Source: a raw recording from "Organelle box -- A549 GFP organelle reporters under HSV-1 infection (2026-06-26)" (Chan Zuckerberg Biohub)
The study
Live human A549 lung adenocarcinoma cells, each well carrying one GFP-tagged organelle marker, are left uninfected or infected with mCherry-tagged herpes simplex virus 1 (HSV-1) at MOI 3 and imaged on a spinning-disk confocal.

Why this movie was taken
It is one field of an infected well (B1), from a collection filmed to follow organelle reporters with and without infection; for this marker there are 32 infected fields (wells B1, C1) and 9 uninfected fields (well A1). It was not chosen for what it shows and may be uneventful. Top left: GFP-tagged NPM1 (nucleolus marker), maximum projection that may not span the cells' whole depth. Top right: label-free phase, one plane. Bottom left: viral mCherry, which fills infected cells, one plane. Bottom right: Hoechst (DNA), one plane. Seven frames at 0, 3, 6, 9, 12, 15 and 18 h after virus was added; 0.352 µm per pixel. Cells can move, divide or detach unseen between frames. Fluorescence is shown with gamma 0.7 at fixed contrast and can saturate; bleaching, drift and focus are uncorrected.

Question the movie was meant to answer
Do the NPM1 signal, the DNA stain, cell appearance and the viral mCherry change over 18 h after virus is added, and if so when and in which cells?

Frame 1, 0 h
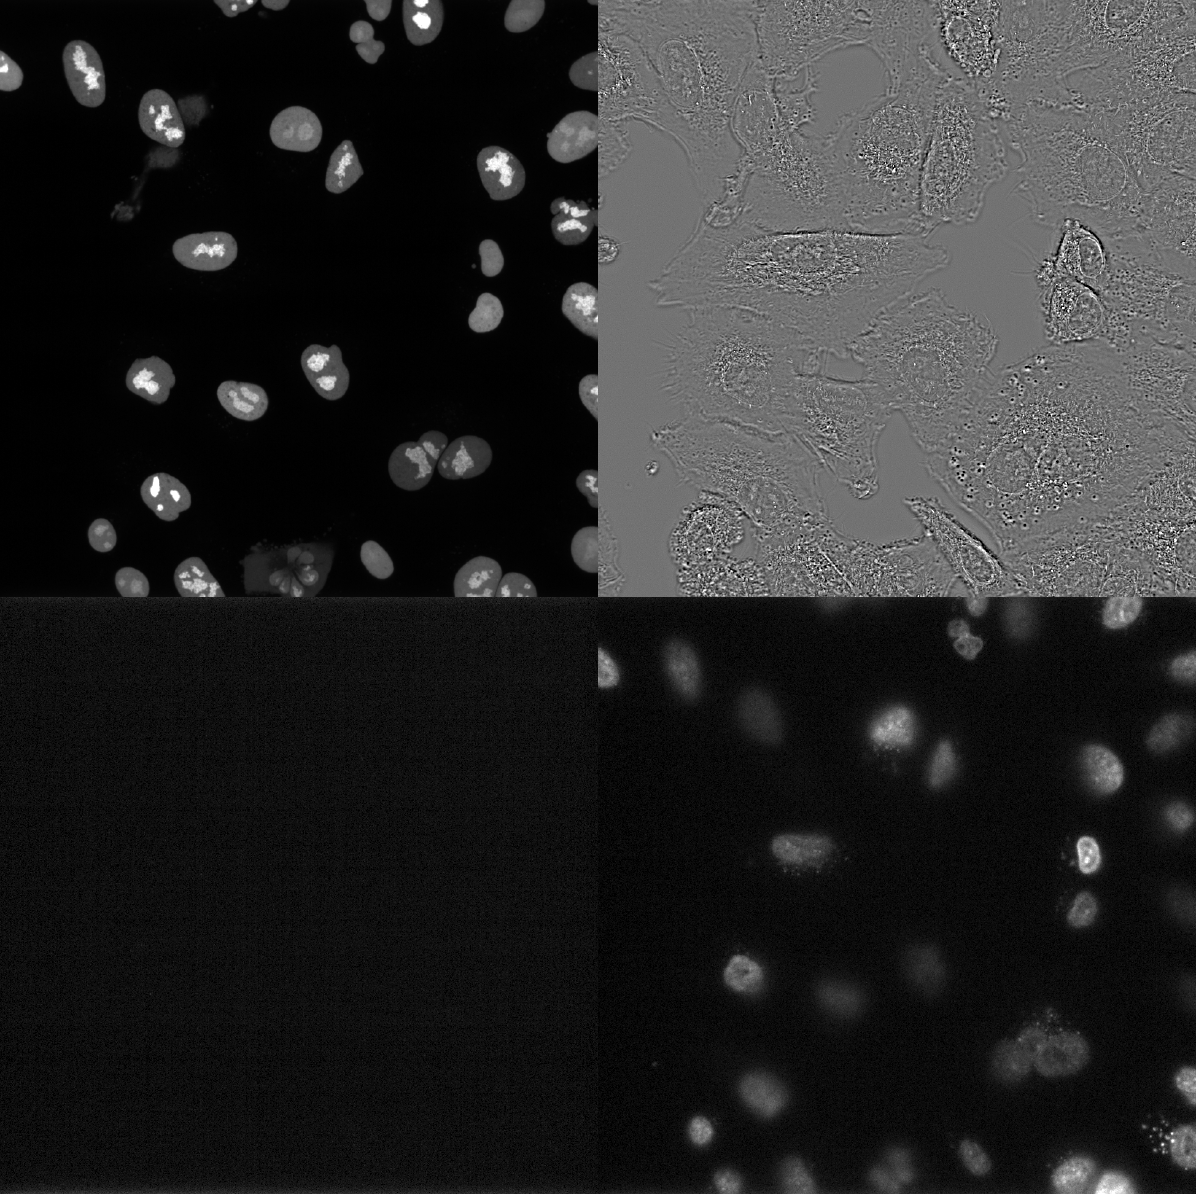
These A549 cells are making ribosomes in their nucleoli, condensates that form around rDNA being transcribed by RNA polymerase I. NPM1 is a scaffold of the outer granular component, where ribosomal subunits mature, and it exchanges continually with the nucleoplasm, so its distribution reports nucleolar organisation. HSV-1 delivers its genome to the nucleus, takes over RNA polymerase II and builds replication compartments there. In other work these compartments displace host chromatin to the nuclear edge (PMC5378911), and NPM1 leaves the nucleolus with help from the viral protein UL24 (PMC3019417). Viral mCherry should show which cells reach viral gene expression, and when.

At 0 h the cells are in a pre-expression state: mCherry is at background everywhere, which does not exclude bound or entering virus. Most cells are flat and spread, with NPM1 in bright, lobed nucleoli above a dimmer nucleoplasmic pool and Hoechst throughout oval nuclei, though several lie out of the Hoechst plane, so chromatin rims cannot be judged in them yet.

The population already varies. Two adjacent compact cells have small nuclei with diffuse NPM1. They could be recent daughters, but post-mitotic-looking pairs in uninfected fields have NPM1 in the cytoplasm and nucleoli already re-forming, which this pair lacks. A few other nuclei also lack clear nucleoli, one large vacuolated cell appears to hold several nuclei, one cell near the lower edge has weak cytoplasmic NPM1 around a lobed nuclear cluster, and NPM1 also lies outside the nucleus in thin, ragged cell pieces at the upper left. Neither diffuse nor cytoplasmic NPM1 alone can therefore be taken as a sign of infection. Hoechst puncta beside some nuclei may be dye in lysosomes or cytoplasmic DNA.

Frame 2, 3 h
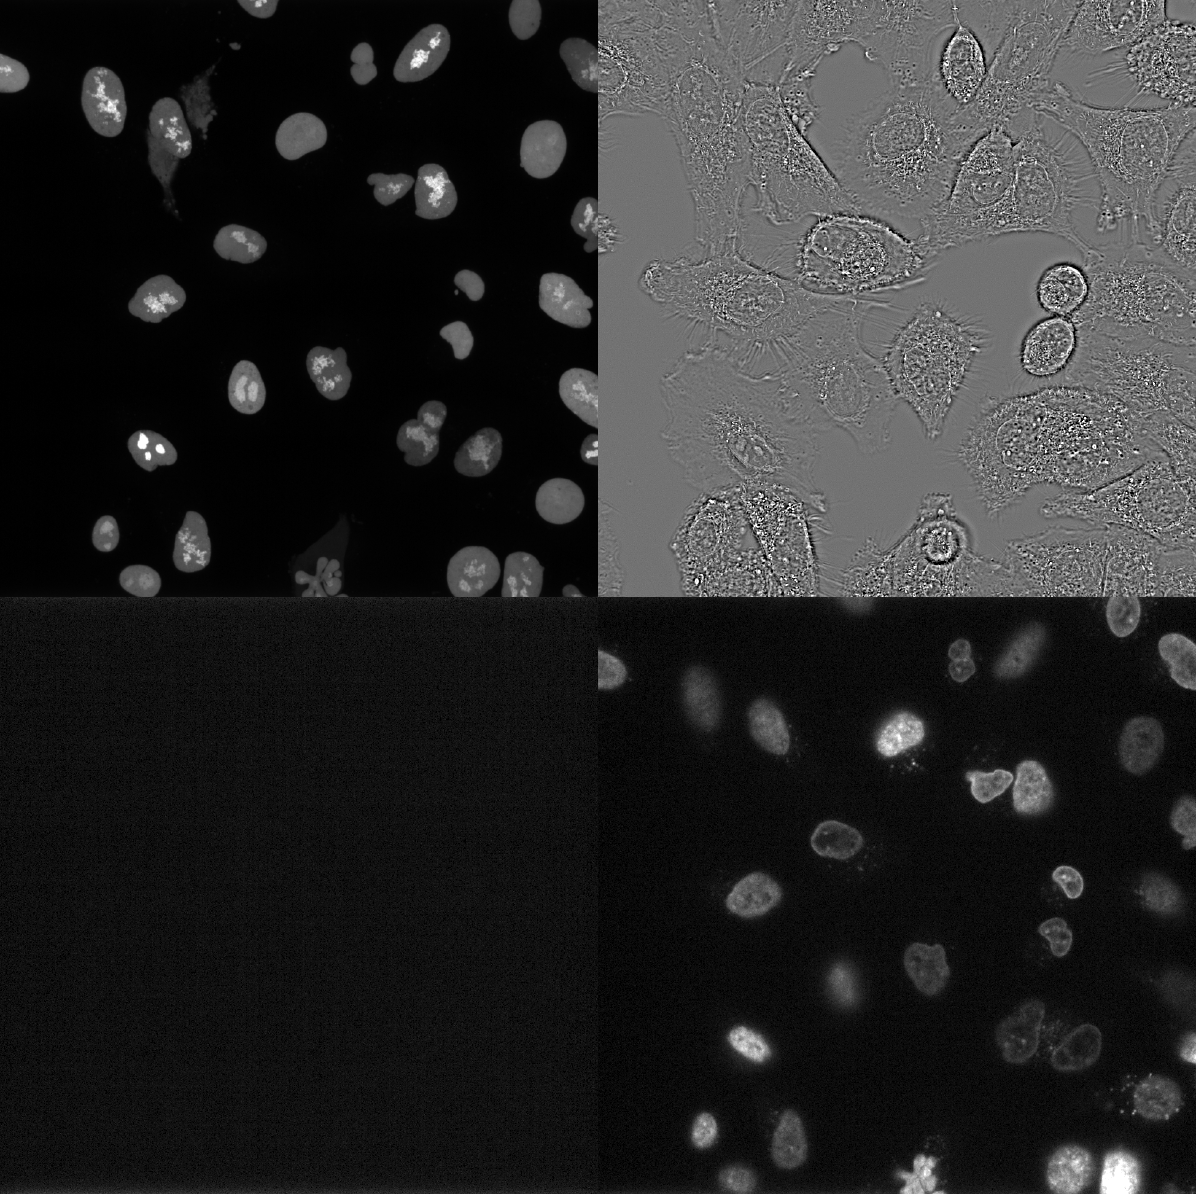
The granular component is loosening in many, but not all, nucleoli while mCherry stays at background. In the notched nucleus near the field centre, two compact NPM1 masses have become dimmer, ragged clumps. Other nuclei show similar fragmentation or contain almost uniform NPM1, consistent with NPM1 shifting into the nucleoplasm: the typical bright-to-dim NPM1 ratio within a nucleus has fallen from about 3.6 to 2.6. Two nuclei toward the lower left keep smooth, well-defined nucleoli, so the response is uneven. Fields from both infected wells drop by a similar proportion. The two uninfected fields examined do not change consistently, one rising and one falling slightly, and their nucleoli stay compact. That makes dye, light or handling a weaker explanation and favours an early effect of the virus or its inoculum, perhaps interference with host transcription that weakens the RNA interactions holding NPM1 there.

Some cells have also pulled in their edges: the elongated cell above centre and the large multinucleate cell are both more compact. Sharper Hoechst rims may partly reflect better focus, so they do not establish chromatin displacement.

The compact pair has rounded further and still lacks nucleoli after 3 h. Daughter cells normally rebuild nucleoli within a couple of hours, so recent division is an unlikely explanation; stress or early infection is possible.

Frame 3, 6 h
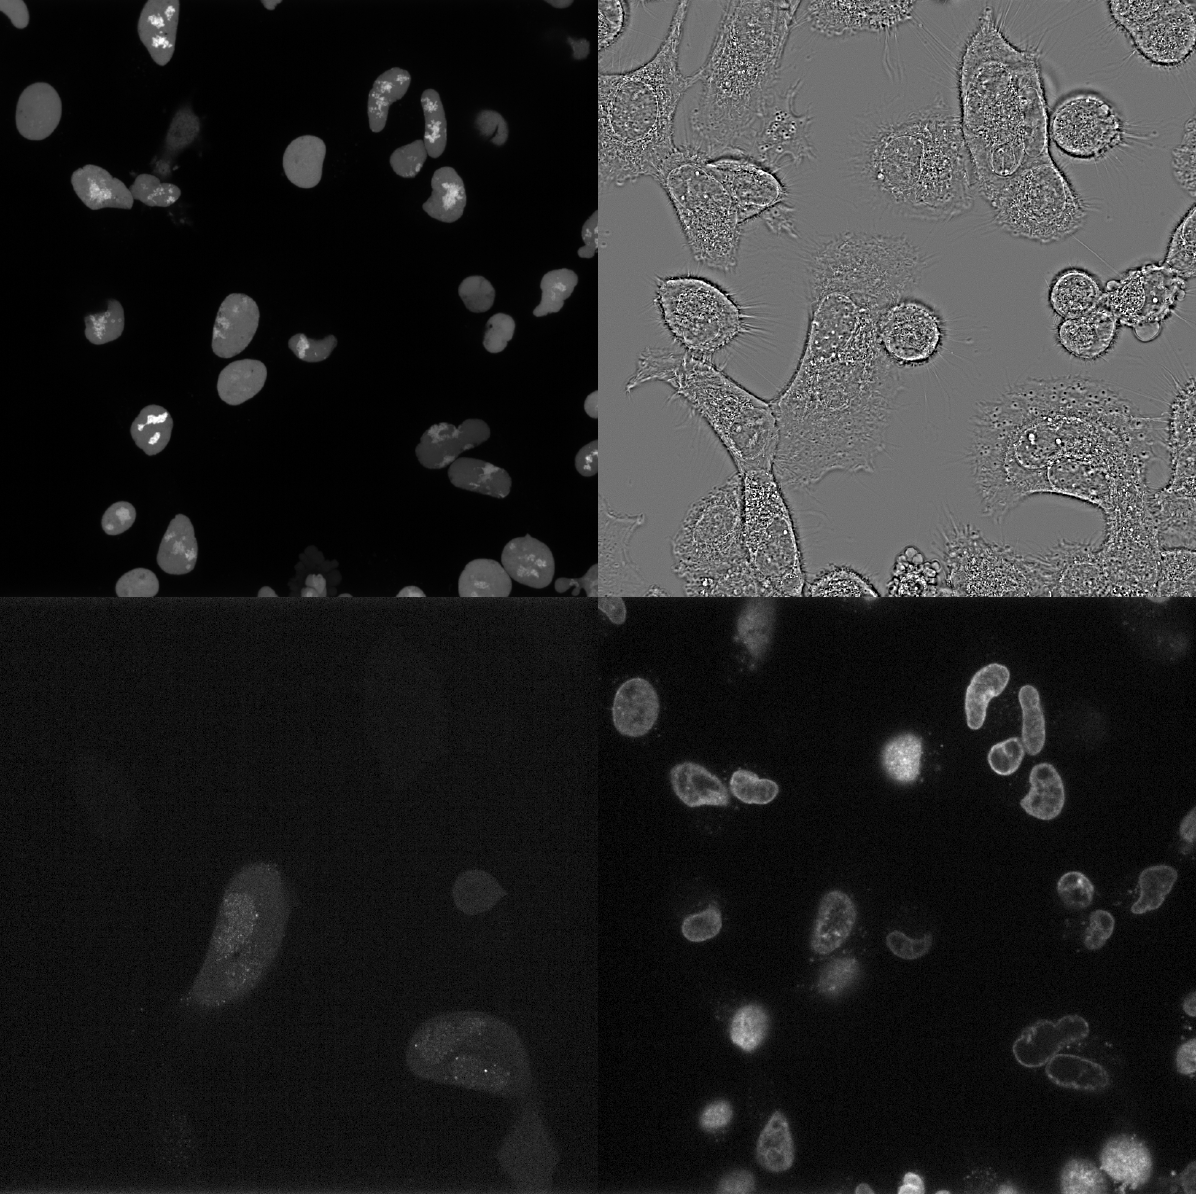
Viral gene expression has become detectable in a few cells, asynchronously across the field: mCherry fills the spread cell near the centre, the large multinucleate cell and one of the compact rounded pair, with a fainter signal in a neighbour below the multinucleate cell. In the first two it is also concentrated in the nuclei as fine puncta. A barely detectable signal in an elongated cell toward the upper right and a cell at the upper left suggests these are just starting. Most others remain near background, so they are uninfected or earlier in infection.

Nuclear reorganisation is clearest in the multinucleate cell, where NPM1 has moved from central clumps into ragged pieces, many near the nuclear edge, and Hoechst outlines dim interiors. Expanding viral replication compartments probably push chromatin and nucleoli outward, though no viral DNA or protein marker shows them directly. The central mCherry-positive nucleus also has NPM1 remnants along one side.

Some mCherry-negative nuclei are fragmented or indented too. Uninfected fields keep compact nucleoli at this time, so these changes probably precede reporter detection, although secondary stress in the infected culture is not excluded. A lower-left, mCherry-negative nucleus keeps bright, if reshaped, nucleoli. Many cells have retracted, opening gaps, whereas uninfected cells spread and close theirs over the same hours. The rounded pair's diffuse NPM1 predates detectable viral expression, so mCherry in one partner does not explain it.

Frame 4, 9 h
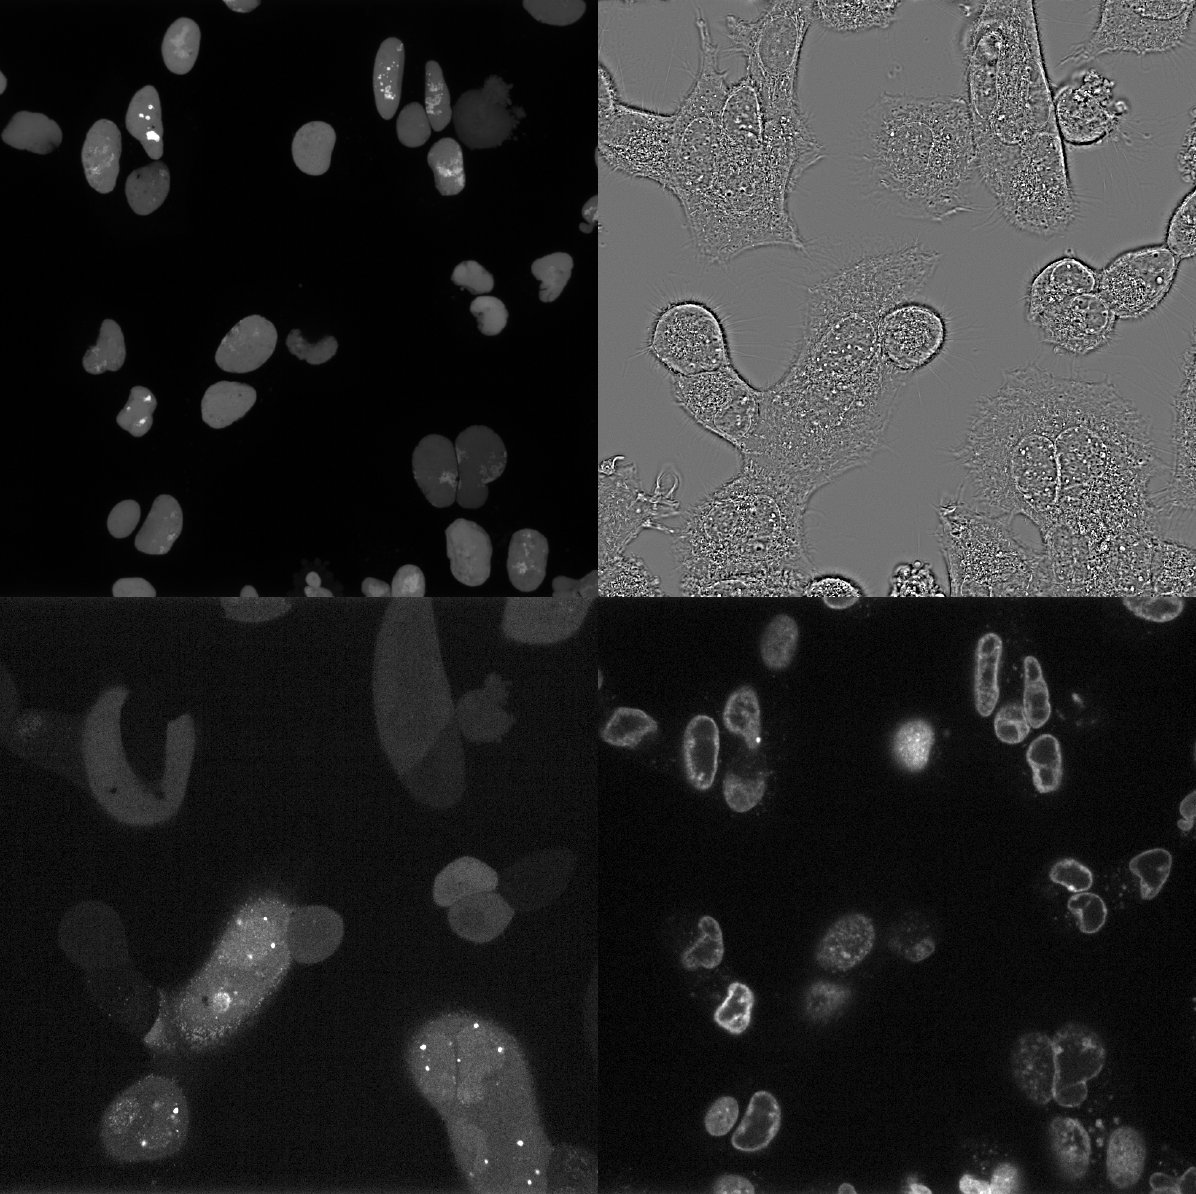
Infection has advanced across much of the field, and nucleoli are losing their NPM1 scaffold. mCherry has strengthened in the cells already positive and now appears in many more, including the second rounded partner, the elongated cells and a cell at the upper left. That cell's two nuclei hold mostly diffuse NPM1, while the nucleus in the adjoining mCherry-poor gap keeps compact, bright nucleoli, which suggests a cell-by-cell effect of infection.

In the multinucleate cell, swollen nuclei press together, their combined area up by roughly a third since 6 h, and NPM1 is reduced to faint scraps, mostly near the edges, probably as viral compartments grow. The nucleolus-rich nucleus at lower left, now with weak mCherry, keeps only small remnants, and Hoechst marks its rim and internal ridges. Diffuse NPM1 in a still mCherry-negative cell above centre shows the link is not exclusive.

A blebbing rounded cell at the upper right has released NPM1 throughout its body, which at 6 h was confined to a nucleus-like disc, and only small Hoechst specks are in the plane. It may have entered mitosis, since a mitotic cell in an uninfected field also has NPM1 throughout and clustered Hoechst; the blebbing leaves early death possible. Bright mCherry puncta could be viral assemblies or reporter aggregates.

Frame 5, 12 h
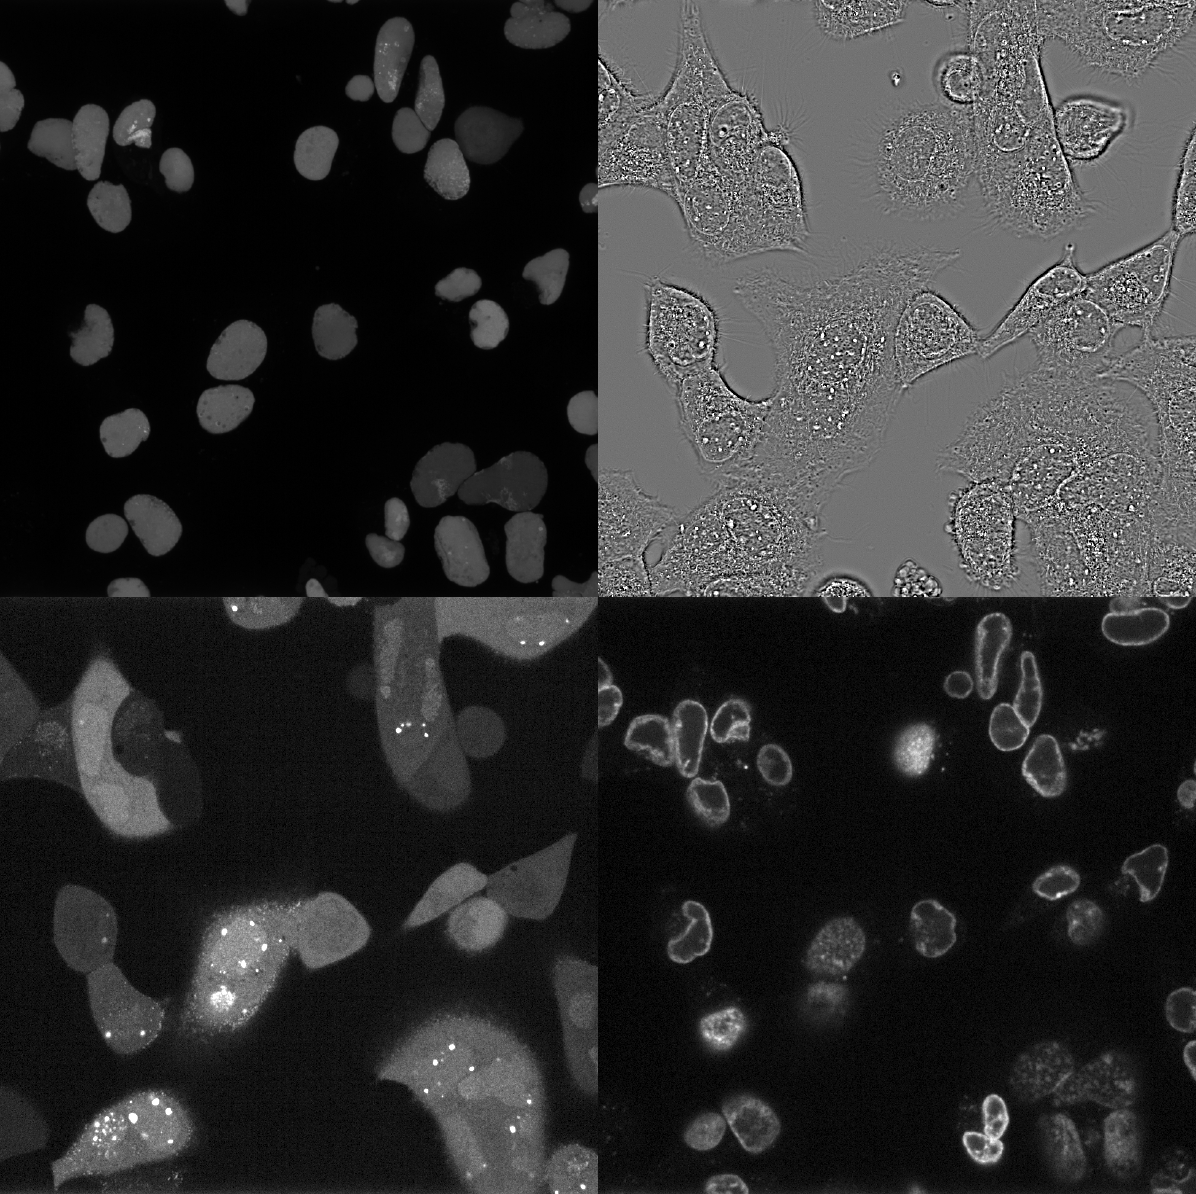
Infection is now in a late, high-expression phase, and most nuclei have lost organised granular components. mCherry brightens widely, is enriched in the nuclei of the elongated cells, and forms more puncta; these could be viral assemblies or reporter aggregates. NPM1 is now nearly uniform in about three quarters of nuclei, including the lower-left nucleus that resisted longest. The upper-left cell with weak mCherry still holds a ragged nucleolar mass, and so does a binucleate cell beside the multinucleate one, which has no detectable cytoplasmic mCherry and probably moved in from the edge. Loss again lags where viral expression lags.

Many infected nuclei now show Hoechst as a thin rim around a dim interior, as expected if replication compartments push chromatin outward. The match with mCherry is imperfect: the weakly positive upper-left cell is already rimmed beside its nucleolar remnant, while the brightest central cell has speckled nuclei, unless this plane misses their rims. The mCherry-negative cell above centre has diffuse NPM1 but Hoechst throughout, so NPM1 dispersal can occur without a visible rim.

Several rounded cells have spread again, so their rounding was reversible. The upper-right rounded cell has stopped blebbing and holds clustered Hoechst specks with NPM1 still throughout its body, which fits an abnormal or stalled mitosis better than completed death.

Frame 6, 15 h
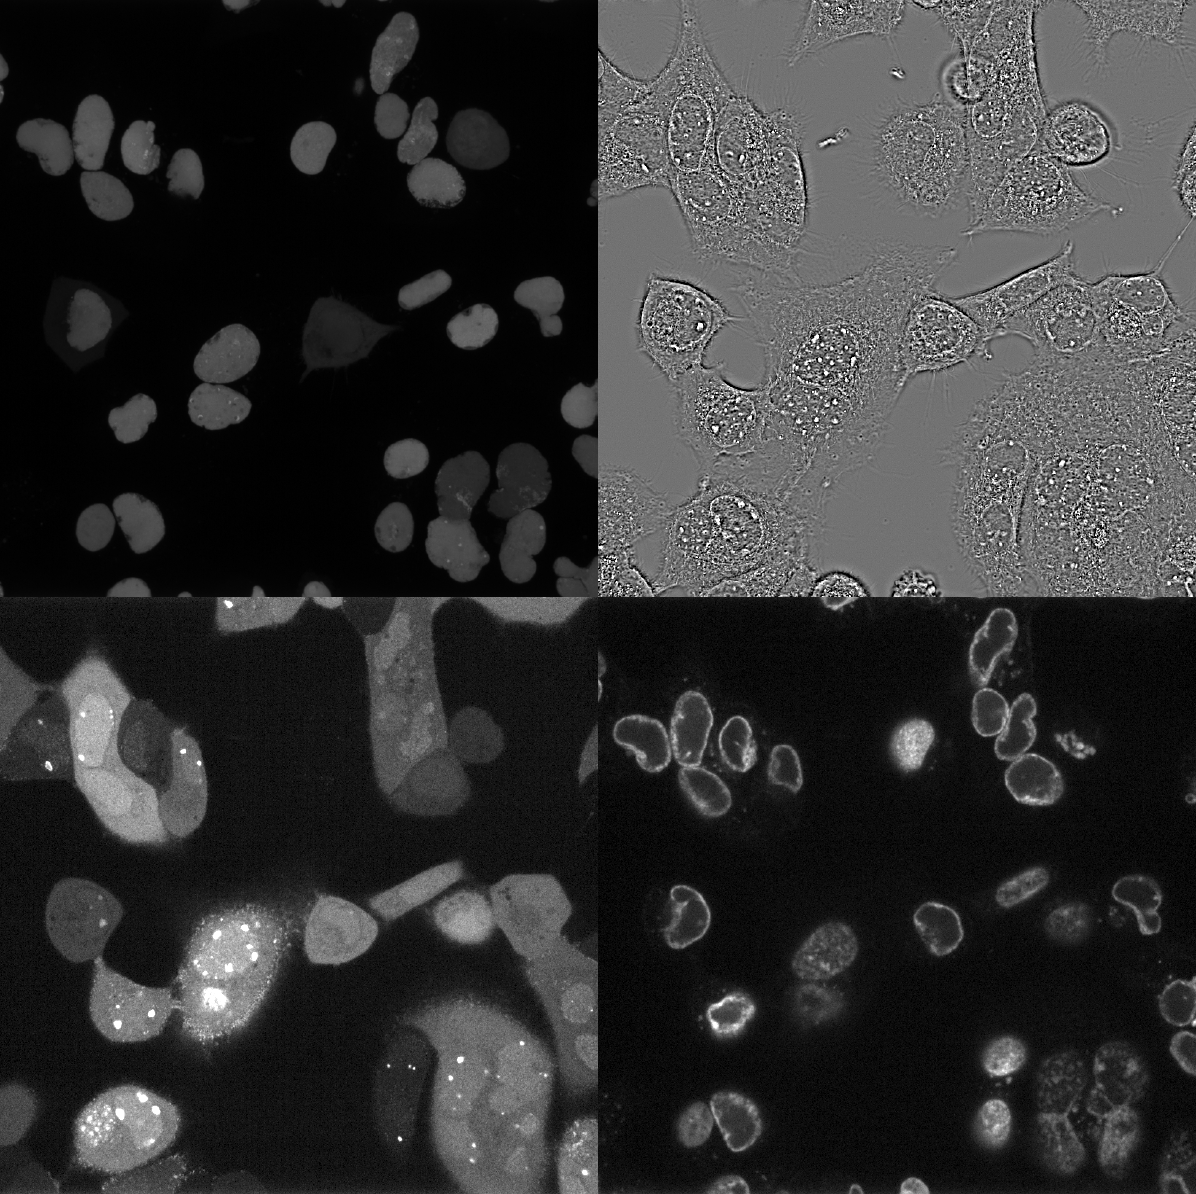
Late infection is now letting NPM1 out of the nucleus in some cells. The compact cell beside the central, strongly mCherry-positive cell held NPM1 in its nucleus at 12 h; NPM1 now fills its whole body at nearly equal level over nucleus and cytoplasm. Its summed NPM1 signal has not risen, so existing protein has redistributed. Its Hoechst rim persists, so this is not mitotic release. The envelope may have ruptured or become leaky, since HSV-1 disrupts the lamina (PMC13757682), but failed import or increased export of this shuttling protein would look similar. A cell at the left shows a milder escape, its nucleus still several times brighter than its cytoplasm.

Infection keeps spreading: the right-hand cell of the upper-left cluster has turned clearly mCherry-positive, and its weakly positive neighbour's nucleolar remnant has collapsed from about 22 to 1 µm². The binucleate cell beside the multinucleate one first shows mCherry now, and its nucleolar masses of 12 h have become largely diffuse, which ties NPM1 loss to the onset of viral expression in a late-responding cell. The mCherry-negative cell above centre is unchanged apart from a few faint mCherry specks.

The central cell's nuclei remain speckled in Hoechst despite intense mCherry. The rounded upper-right cell keeps tightly clustered Hoechst, favouring stalled mitosis without excluding death.

